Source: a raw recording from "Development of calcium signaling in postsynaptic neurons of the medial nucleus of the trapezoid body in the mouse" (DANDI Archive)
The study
The medial nucleus of the trapezoid body (MNTB) is an auditory brainstem relay of glycinergic neurons, each driven by a giant glutamatergic synapse, the calyx of Held. The authors imaged calcium in MNTB neurons in slices from mice aged one day to three weeks, spanning hearing onset at about day 12, while giving receptor agonists or trains of electrical stimuli.

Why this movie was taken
It is one of many recordings made to compare receptors and ages, not chosen for what it shows. AMPA, an agonist of AMPA-type glutamate receptors, was applied to a slice from a male mouse at postnatal day 8; when and at what dose is not stored. Widefield fluorescence of GCaMP (brighter as calcium rises), 199 frames about 3 s apart, 0 to 594.7 s; pixels binned 3x3, scale not recorded. Left: raw fluorescence, not bleach-corrected. Right: smoothed dF/F against the first 40 s, roughly bleach-corrected, no background subtraction; dark grey is no change, black -9.9%, white +29.7%. Motion is not corrected: paired light and dark edges suggest movement, slowly darkening cells may be bleaching, and bands or uniform shifts may be optical. The correction assumes linear fading up to the last 40 s, so slow changes are uncertain.

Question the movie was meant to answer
Does calcium in MNTB neurons at this age change when AMPA is applied, and if so in which cells, when and for how long?

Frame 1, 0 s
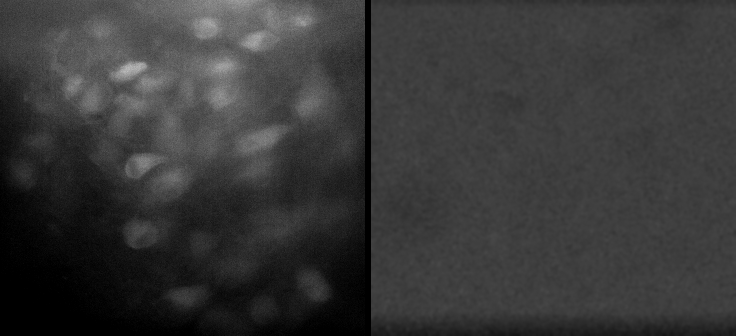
The neurons in this slice are at rest, with no cell showing a calcium transient before any visible response to AMPA. A few dozen GCaMP-expressing cell bodies, probably MNTB principal neurons, lie at different depths, so some are crisp and others blurred. Several show a brighter rim around a dimmer centre, as expected if the sensor fills the cytoplasm and is largely kept out of the nucleus. Differences in raw brightness probably reflect expression, depth and illumination more than resting calcium.

In the intact circuit, each principal neuron is driven by one calyx of Held, whose glutamate opens AMPA and NMDA receptors, and the neuron then sends glycinergic inhibition to other auditory nuclei. At postnatal day 8, before hearing onset, other work shows that this pathway carries spontaneous bursts originating in the cochlea, an input the slice has lost.

Bath AMPA bypasses the calyx. It should depolarize the neurons and open voltage-gated calcium channels, with some direct entry if calcium-permeable AMPA receptors are present; pumps, exchangers and mitochondria would then clear the load. The dF/F is nearly uniform, with no cell outlines in the close-up. That is partly built in, since this frame belongs to the baseline, but a strongly active cell should still stand out.

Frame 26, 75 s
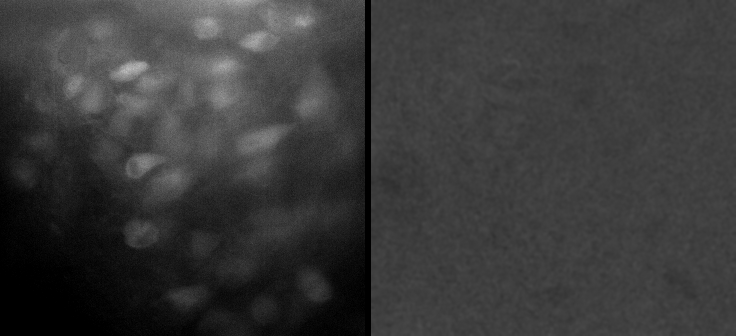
The neurons stay essentially at rest for these 75 s, with no sustained calcium rise in any cell body. From about 40 s this flatness is no longer built in by the baseline, so it is real evidence that AMPA has either not reached the tissue or is not yet depolarizing the neurons enough to load them with calcium. The recording cannot separate these without the application time.

One triangular neuron may be briefly active: between about 54 and 69 s its soma sits some 0.7% above its surroundings and then sinks back by 75 s. So small a rise could be a few spikes or noise. Otherwise the quiet fits a slice cut off from the cochlea, where the calyces have lost the source of their prehearing bursts, although brief transients could be missed at this sampling.

The faint darkening in the dim tissue at one flank of the cell group does not outline cells, and two opposite edges dim sharply for one frame at 27 s, in the raw image too. Both are probably optical rather than falls in calcium. Some deeper somata look slightly crisper by 75 s, with faint edges in the dF/F, which suggests a small drift.

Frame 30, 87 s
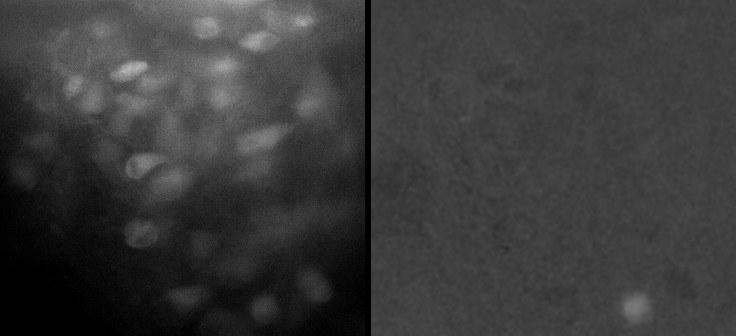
A single neuron at the edge of the cell group has begun to load with calcium, the first clear response in this slice. Its soma is barely above baseline at 78 s, then climbs steadily to about +7% dF/F by 87 s, and it also brightens in the raw image. Without background subtraction, its true rise is probably larger.

A climb over about 9 s without decay suggests sustained depolarization or repeated firing, with calcium entering faster than pumps and exchangers remove it, rather than an isolated spike. Whether AMPA drives it is doubtful. In five other recordings of this dataset, four with AMPA and one with NMDA, the tissue brightens sharply only from about 145-156 s, and one AMPA slice also had a few isolated soft-edged spots that rose near 60 s. So this neuron may have become active on its own, or be an unhealthy cell. An unusually early or sensitive contact with the drug remains possible.

All other somata remain flat. The adjacent oval cell darkens slightly, a change already faint at 75 s, so it more likely reflects bleaching or drift than inhibition by the active neuron.

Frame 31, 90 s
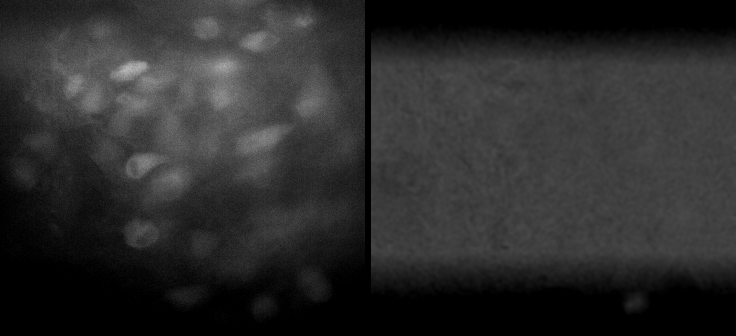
The active neuron is still loaded with calcium at 90 s, and no other cell has visibly joined it. Its soma remains brighter than its immediate surroundings, although its dF/F value now reads below baseline. That apparent fall is not calcium clearance: straight dark bands cross cells and empty tissue alike at two opposite edges of the field within one 3 s frame, and the raw image dims there too, so light delivery or camera timing probably changed. Because the surroundings are clipped at the bottom of the scale, the neuron's calcium could be rising, holding or starting to fall.

Between the bands, where the measurement still holds, the somata stay flat. If AMPA is washing in, it has not yet depolarized these neurons enough to load them detectably. Cells under the bands, including the active neuron's neighbours, cannot be judged quantitatively here, and their darkening should not be read as inhibition.

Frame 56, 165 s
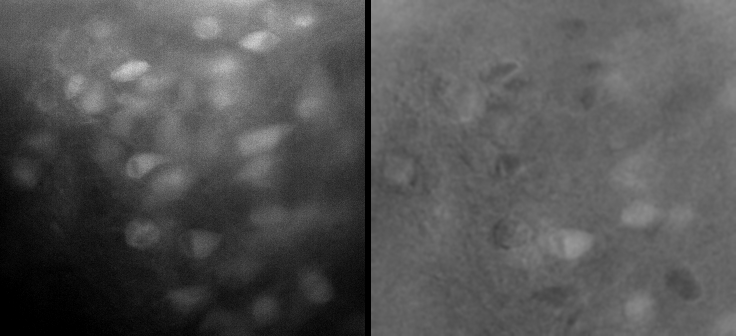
Calcium begins to rise across the tissue near 150 s, with individual neurons loading on top of that shared rise. Almost every part of the field starts to brighten between 147 and 153 s, reaching about +6% by 165 s. Other AMPA and NMDA recordings of this dataset also start their steep rise at about 145-156 s, so this is probably when AMPA reaches the neurons. A shared light or solution-exchange effect is less likely, since cells differ. Between 153 and 165 s a triangular neuron climbs from about +3% to +12%, and a soma beside a deeper one lights up to nearly +11%, with weaker rises elsewhere.

Before this, activity was confined to two somata. The first neuron kept its load when the bands cleared, confirming that its dip at 90 s was optical, then lost about a third of its excess by 140 s. The deeper soma rose slowly from about 96 s and held about 3% above its surroundings. Both probably began before the drug arrived.

The new entry probably runs through voltage-gated channels, possibly with calcium-permeable AMPA receptors; cells may differ in threshold, receptor number or drug access. Out-of-focus cells and neuropil probably supply much of the shared rise, so weak responses are uncertain. The oval neighbour does not exceed this background; its relative darkness is not evidence of inhibition.

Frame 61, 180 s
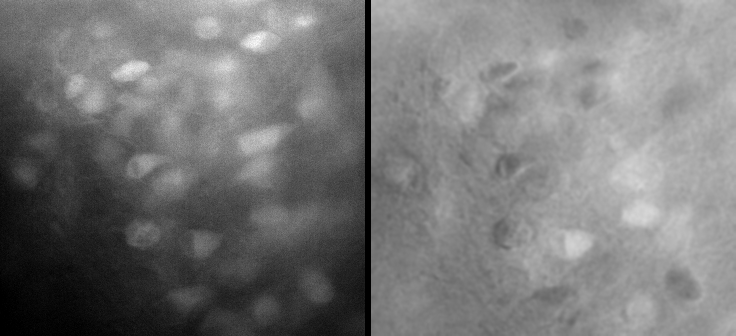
The response is broadening from a few neurons to much of the tissue, which strengthens the case that AMPA has reached the slice. The soma beside the deeper one and the triangular neuron keep loading, to over +20% dF/F, and a large blurred cell body next to them climbs almost as high from a weak start. The deeper soma, active earlier, reaches about +19% but now only slightly exceeds the tissue around it. None has begun to recover, so calcium entry still outpaces clearance in these cells.

The tissue between cells also rises frame by frame, from about +6% to +14% on average, and from about +8% on the dim flank to about +19% on the side holding these responders. That gradient favours calcium rising in out-of-focus somata, dendrites and possibly calyces over a uniform optical shift, although a lamp or focus change could contribute.

The first neuron now stands out less, because its surroundings are catching up rather than because its calcium is falling. The oval neighbour and several other sharp somata brighten only as haze would predict, or less, so their own response remains unproven. The tissue is also starting to slip sideways, which can add light or dark edges.

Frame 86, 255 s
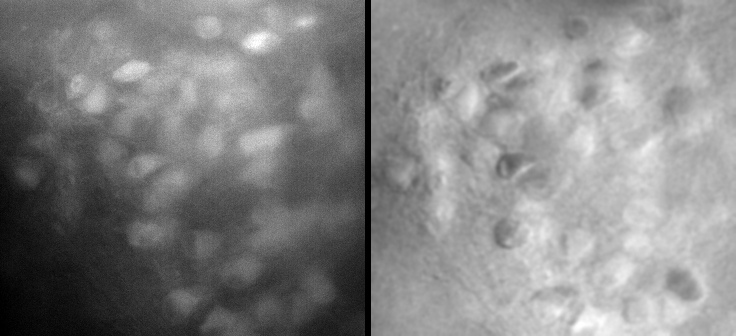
The calcium response is now passing between neurons: early responders lose ground while later ones load. The triangular neuron and the soma beside the deeper one peak near 200 s, at about +26-27%, then fade toward their surroundings by 255 s, and the large blurred cell body peaks around 192-204 s before fading. Meanwhile a soma near the centre of the group brightens by 216-231 s, a very bright soma at the far edge gains on its surroundings from about 180 s, and others at the first neuron's edge of the group emerge from about 231 s and are still bright at 255 s.

The tissue between cells rises fastest before 190 s and plateaus at about +20% near 204 s, from roughly +11% on the dim flank to +25% near the responders, then falls to about +17% by 255 s. The early cells' decline probably reflects receptor desensitization, calcium-channel inactivation or extrusion catching up; falling AMPA cannot be excluded. Because the field began to rise almost together, late recruitment may owe more to thresholds, receptor number or local depth than to a drug front crossing the group.

Most of the tissue shifts sideways during this rise, by about a tenth of a soma width, and the oval neighbour by more. This explains many paired light-dark edges and its persistent darkness; some cell swelling could contribute, since the shift is uneven.

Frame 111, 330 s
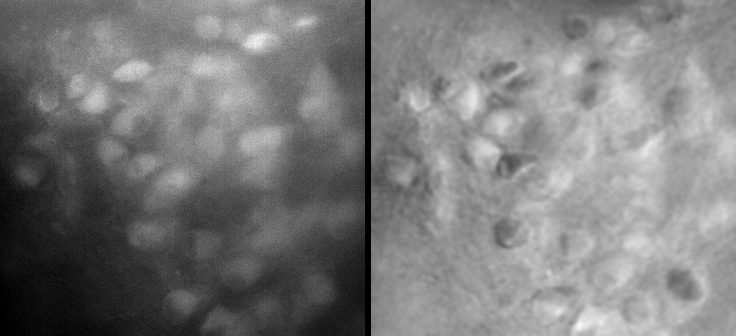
Calcium loading has now reached a new set of neurons, most of them on the dimmer flank of the cell group, while much of the earlier-loaded tissue recovers. One flank soma, already elevated, peaks at about 291 s near +27% and then eases back. Two neighbours climb from about 267 s to a peak near 303 s, at about +23%, and have started to ease by 330 s. An outlying ring-shaped soma climbs from about 285 s and is at its brightest by 330 s, as does a central elongated soma. Recruitment is not confined to the flank: a soma in the upper centre of the bright group peaks at about 303-312 s, and another near its far edge also brightens.

The haze between cells falls gradually, and several lower somata fade with it, so extrusion or reduced entry now probably dominates there, though bleaching could contribute. Local rises against this falling background argue against a uniform optical cause, and the sideways shift barely grows over this interval, so it does not explain them; a slow focus change could still add to some. Their scatter across the group fits differing thresholds, receptor numbers or depths at least as well as slow drug penetration; synaptic relay is possible but untested.

The persistently dark cells keep their paired light-dark edges, so displacement remains likelier than calcium loss.

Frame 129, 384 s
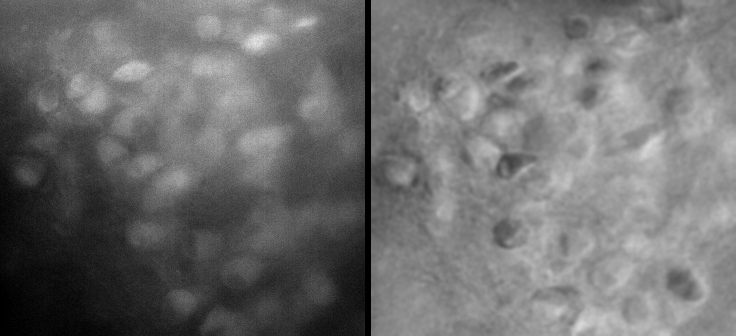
Recovery now dominates over recruitment: calcium is falling across most of the cell group, though it has not returned to baseline. The average signal drops from about +15% to +13% by 384 s, against about +20% at its peak. The flank neurons that loaded last time dim gradually; the central elongated soma peaks at about 336 s and the outlying ring-shaped soma stands out most at about 342 s, and both are weaker by 384 s. This slow decline over tens of seconds suggests that entry has dropped below extrusion, probably through receptor desensitization, calcium-channel inactivation or AMPA washing out; uncorrected bleaching could add to it.

Recruitment has effectively stopped. No further soma clearly gains on its surroundings after about 342 s. A soma at the outermost flank, with a dark outline, keeps its contrast while its own signal falls, so it is more likely displaced or swollen than newly loaded.

The sharp bright streak beside the large central soma barely changes while its surroundings fade, so it too is more likely displacement than lasting calcium entry.

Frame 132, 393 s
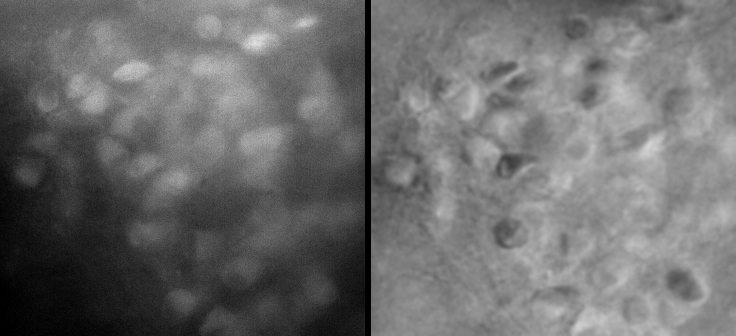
The neurons continue their slow recovery, with no clear new recruitment over these 9 s. The tissue between cells is only slightly dimmer by 393 s, and most responding somata keep nearly the same contrast with their surroundings. The flank neurons are still above baseline, so calcium is being cleared over tens of seconds or more, probably because some entry persists while extrusion slowly gains. So small a step could also include residual bleaching error.

The sharp darkening at two opposite edges of the field at 387 and 390 s is not a calcium event. It crosses cells and empty tissue in straight bands, dims the raw image too, and is gone by 393 s, when the covered somata return close to their 384 s levels, including one still bright at the edge of the group. This repeat of the 90 s pattern supports reading both as a light or camera fault, and shows that the neurons kept their calcium load through it.

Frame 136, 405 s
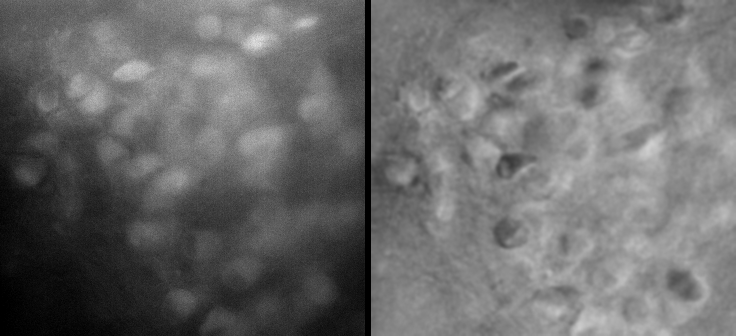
The neurons are still in slow, partial recovery, and over these 12 s no soma clearly starts a new calcium rise. The responding flank cells stay above baseline and hold most of their contrast with the tissue around them, so calcium clearance is only slightly ahead of whatever entry remains. Continued weak AMPA receptor activation, or slow release from mitochondria that took up calcium earlier, could probably sustain such a tail, but the recording cannot tell these apart.

The most noticeable change is in a rounded central soma, whose pale rim around a darker centre becomes fainter by 405 s. That could be cytoplasmic calcium falling around a nucleus that excludes the sensor, but the step is small and a slight focus shift would look similar. The streak beside the large central soma and the persistently dark cells keep their paired edges, still favouring displacement over local calcium signalling.

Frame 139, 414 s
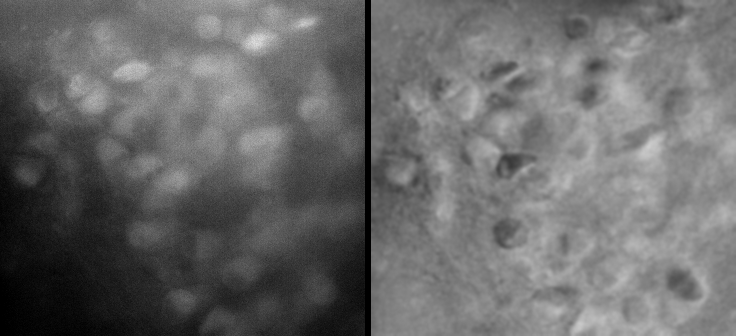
The neurons are still slowly clearing calcium, and no new soma joins the response by 414 s. The tissue between cells is slightly dimmer than at 405 s, and a few flank somata lose some contrast with it, while others, including the outlying ring-shaped soma, remain above baseline. This gradual, uneven decline suggests that extrusion only narrowly exceeds the remaining entry, with cells probably differing in receptor desensitization, drug exposure or pump capacity. Over 9 s, however, a small bleaching error could account for part of it.

The intervening darkening at two opposite edges, at 408 and 411 s, is the same optical fault as before: it crosses cells and empty tissue and clears completely by 414 s, so the covered neurons did not briefly lose calcium.

One pair of flank somata looks crisper in the raw image by 414 s, with clearer rims, so a slight focus shift may exaggerate their apparent recovery. The persistently dark cells are unchanged.

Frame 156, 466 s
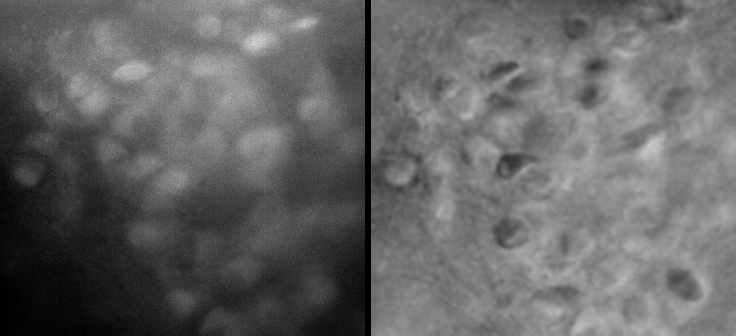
The neurons keep clearing calcium slowly, and no soma starts a new rise during these 52 s. The decline is clearest on the dimmer flank that was recruited late: the paired somata and the neighbouring tissue lose contrast gradually, and the outlying ring-shaped soma that lit up last loses about a quarter of its remaining excess and becomes hard to resolve. The rounded central soma also fades further. This recovery, without any sudden drop, suggests that remaining entry shrinks a little faster in some cells than in others, probably through differences in desensitization, drug washout or extrusion capacity.

Recovery is far from complete: the average signal only falls from about +11% to +10%, half of its peak. The correction for bleaching is negligible here, because the raw fluorescence is itself still above its starting level. Bleaching could therefore contribute to the decline, but the remaining elevation is not created by the correction.

A more outlying soma with a dark outline keeps its contrast, as do the bright streak beside the large central soma and its dark partner. Such fixed pairs again favour displacement, perhaps with swelling, over sustained local calcium entry.

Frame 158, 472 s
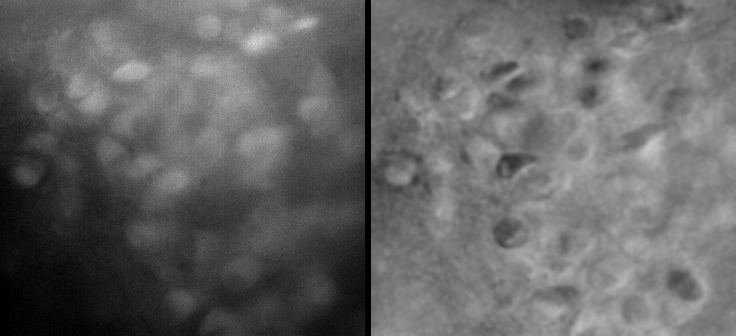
The neurons did not visibly change their calcium state over these 6 s: no soma starts a new rise, and the late-recruited flank cells, including the outlying ring-shaped soma, are about as far above their surroundings at 472 s as at 466 s. The remaining load is therefore clearing too slowly to resolve over this interval, consistent with extrusion only slightly exceeding residual entry or mitochondrial release.

The darkening at two opposite edges at 469 s is the same light or camera fault as before. It dims cells and empty tissue together in the raw image and is gone by 472 s, when the covered somata regain their earlier levels, far too quickly and uniformly for neurons to unload and reload calcium. The flank pair again looks slightly crisper in the raw image, so a small focus change is likelier than a new response. The persistently dark cells are unchanged and still give no evidence of inhibition.

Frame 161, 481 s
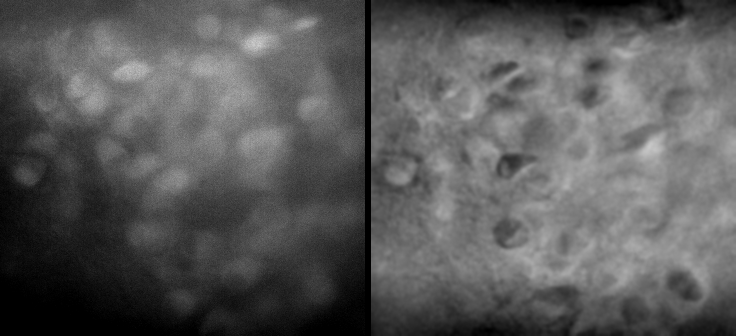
The neurons show no resolvable change in calcium over these 9 s. No soma starts a new rise, and the late-recruited flank cells, including the outlying ring-shaped soma, keep about the same contrast with the tissue around them through 481 s. The slow tail therefore continues, with residual entry or mitochondrial release probably almost matching extrusion, although any small decline would be hidden by frame-to-frame variation.

The darkening at two opposite edges at 481 s is the recurring light or camera fault. It dims cells and empty tissue together, having been absent at 478 s, so the covered somata, including those at the first responder's edge of the group, cannot be judged here. Between the bands, cells and intervening tissue look at most slightly paler together, which is not evidence of renewed AMPA-driven loading. The streak beside the large central soma and the persistently dark cells keep their form, still favouring lasting displacement.

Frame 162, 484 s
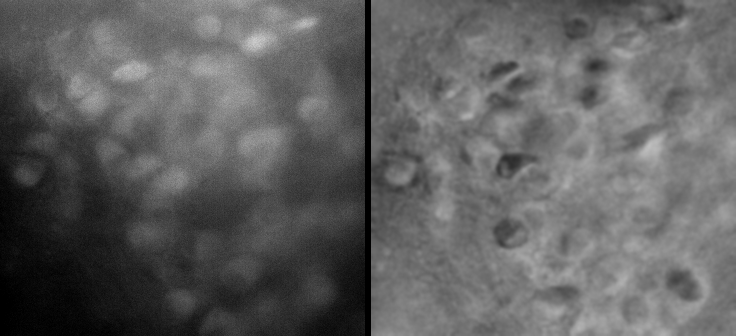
The neurons did not visibly change their calcium state over these 3 s. No soma starts a new rise, and the late-recruited flank cells, including the outlying ring-shaped soma, stand about as far above their surroundings as before. The slow tail of the AMPA response therefore continues, with residual entry or mitochondrial release probably still nearly balancing extrusion.

The somata hidden at two opposite edges at 481 s are readable again at 484 s, close to their earlier levels and with no sign of a response begun under the bands. Cells and intervening tissue in the middle of the field become slightly darker together as the edges recover. That supports reading their small paling at 481 s as part of the same light or camera fault, and it means this dimming is not a step of calcium clearance. The persistently dark cells and the streak beside the large central soma are unchanged.

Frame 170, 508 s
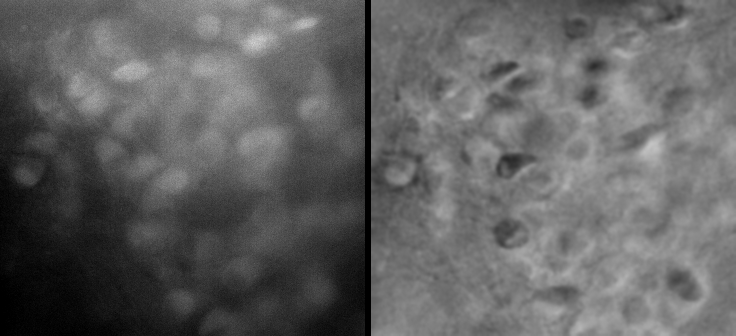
The neurons remain in the slow tail of the AMPA response, and no soma starts a new calcium rise over these 24 s. The late-recruited flank somata and the tissue around them are at most slightly dimmer by 508 s. The outlying ring-shaped soma, brightest at about 330-342 s, now stands only about 2% above its surroundings, roughly a third of its peak contrast. The tissue as a whole is still about 9% above its starting level, so weak entry or mitochondrial release may be nearly offsetting extrusion, although a lasting focus change could also leave tissue looking brighter than its baseline.

That caution matters most for the more outlying soma with a pale body and a dark outline that persists throughout, as displacement or swelling would produce. Its brightness is therefore weak evidence of retained calcium, and it should not be confused with the late-recruited ring-shaped soma beside it. The small shared dimming could be bleaching, and the persistently dark cells are unchanged.

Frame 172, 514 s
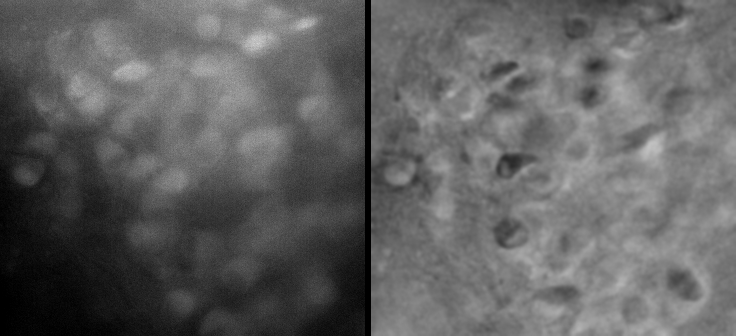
The neurons show no resolvable change in calcium over these 6 s: no soma starts a new rise, and the late-recruited flank cells, including the outlying ring-shaped soma, stand about as far above their surroundings at 514 s as at 508 s. Any clearance is too slow to see over this step, so the tail fits residual entry or mitochondrial release nearly matching extrusion, with displacement still able to mimic part of it.

The darkening at two opposite edges at 511 s is the recurring light or camera fault, since cells and empty tissue dim together in the raw image and the covered somata are back near their earlier levels by 514 s. The tissue between the bands stays level through that frame, so the fault hides no brief calcium rise there. The persistently dark cells and the streak beside the large central soma are unchanged.

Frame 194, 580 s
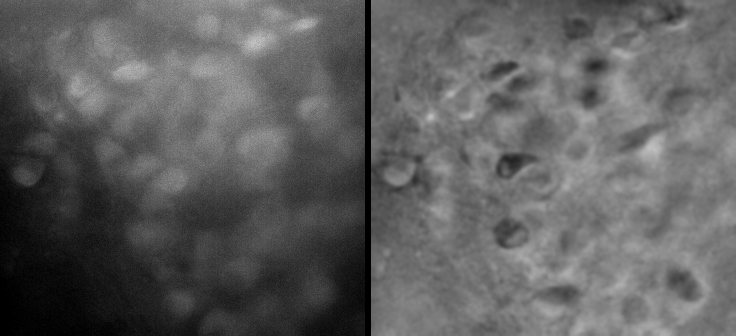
The neurons are still recovering very slowly, and no soma clearly starts a new calcium rise over these 66 s. The tissue between cells darkens slightly, and the outlying ring-shaped soma and its flank neighbour lose most of their remaining contrast, so in those cells extrusion is probably still gaining on residual entry. Recovery is incomplete: the average signal is still about 9% above its starting level, over 40% of its peak. Bleaching would lower rather than raise that value, so it points to retained calcium, unless a change in focus or light has raised the whole field.

One small spot near the paired flank somata, already faintly brighter than its surroundings, strengthens steadily through the interval, in the raw image too. It is smaller than a soma, so it could be calcium in a process or swelling, or a bright structure moving into focus; AMPA-driven recruitment is not established.

The outermost soma now has a bright lower part against a dark upper edge. It has slid back almost to its original position sideways, so this pattern fits a change in depth or shape better than retained calcium. The streak and persistently dark cells are unchanged.

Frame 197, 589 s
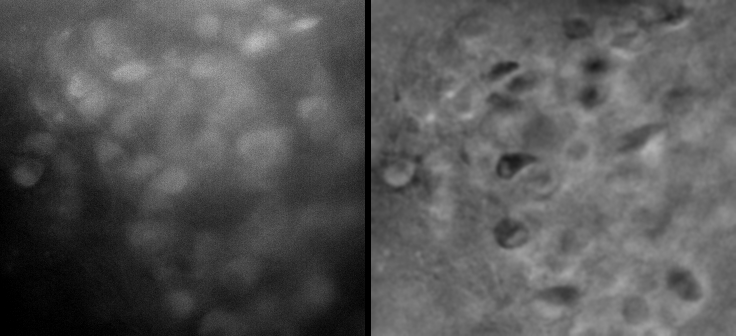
The neurons show no resolvable change in calcium over these 9 s. No soma starts a new rise, and the dark-outlined outermost soma and the small spot near the paired flank somata keep their contrast with the tissue around them, while the late-recruited ring-shaped soma has almost merged with its surroundings. By 589 s somata and intervening tissue are all slightly darker together. A shared step within one 3 s frame is more likely a small change in light than faster extrusion, since clearance has differed from cell to cell and taken tens of seconds.

The darkening at two opposite edges at 583 s is the recurring light or camera fault, gone by 586 s, with the covered somata back near their earlier levels.

Near the end of the recording, over half of the loading has faded, but the tissue has not returned to its starting level: it still sits about 7-8% above it. Some calcium is probably retained, although a slow change in focus or light cannot be excluded. The persistently dark cells and the streak beside the large central soma keep their form, still favouring displacement or a change in depth over calcium loss or entry.

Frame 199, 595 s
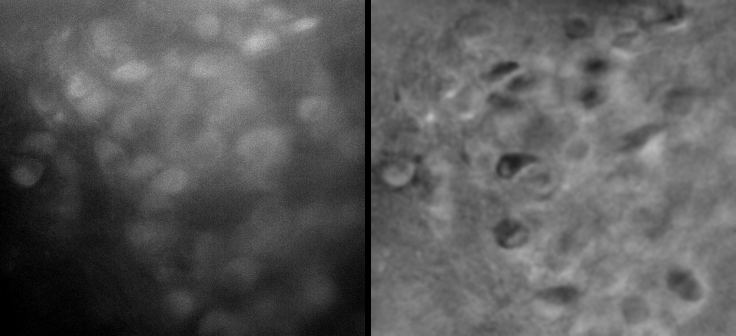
The neurons end the recording without a resolvable change in calcium: no soma starts a new rise over these 6 s, and the dark-outlined outermost soma, the streak and the persistently dark cells keep their form. The tissue looks at most slightly paler from 592 s, so the small shared darkening at 589 s was probably light variation, not clearance.

Taken together, two somata became active at about 80-100 s, then most of the tissue began to rise within about 6 s near 150 s. Many but not all visible MNTB neurons stood out above that shared rise, at times spread from about 153 to 340 s, and the signal then fell over minutes to about 40% of its peak. The shared onset, matched in other AMPA and NMDA recordings of this dataset, fits AMPA arrival near 150 s, with depolarization opening voltage-gated calcium channels and perhaps some entry through AMPA receptors, until desensitization, washout and extrusion gained. The earlier two somata probably preceded the drug. The entry route and the drug's role remain inferred, because there is no stored application time or receptor block. The dark cells cannot be called non-responders or inhibited, since movement may hide their signals. Recovery was incomplete, as far as focus and light stayed stable.

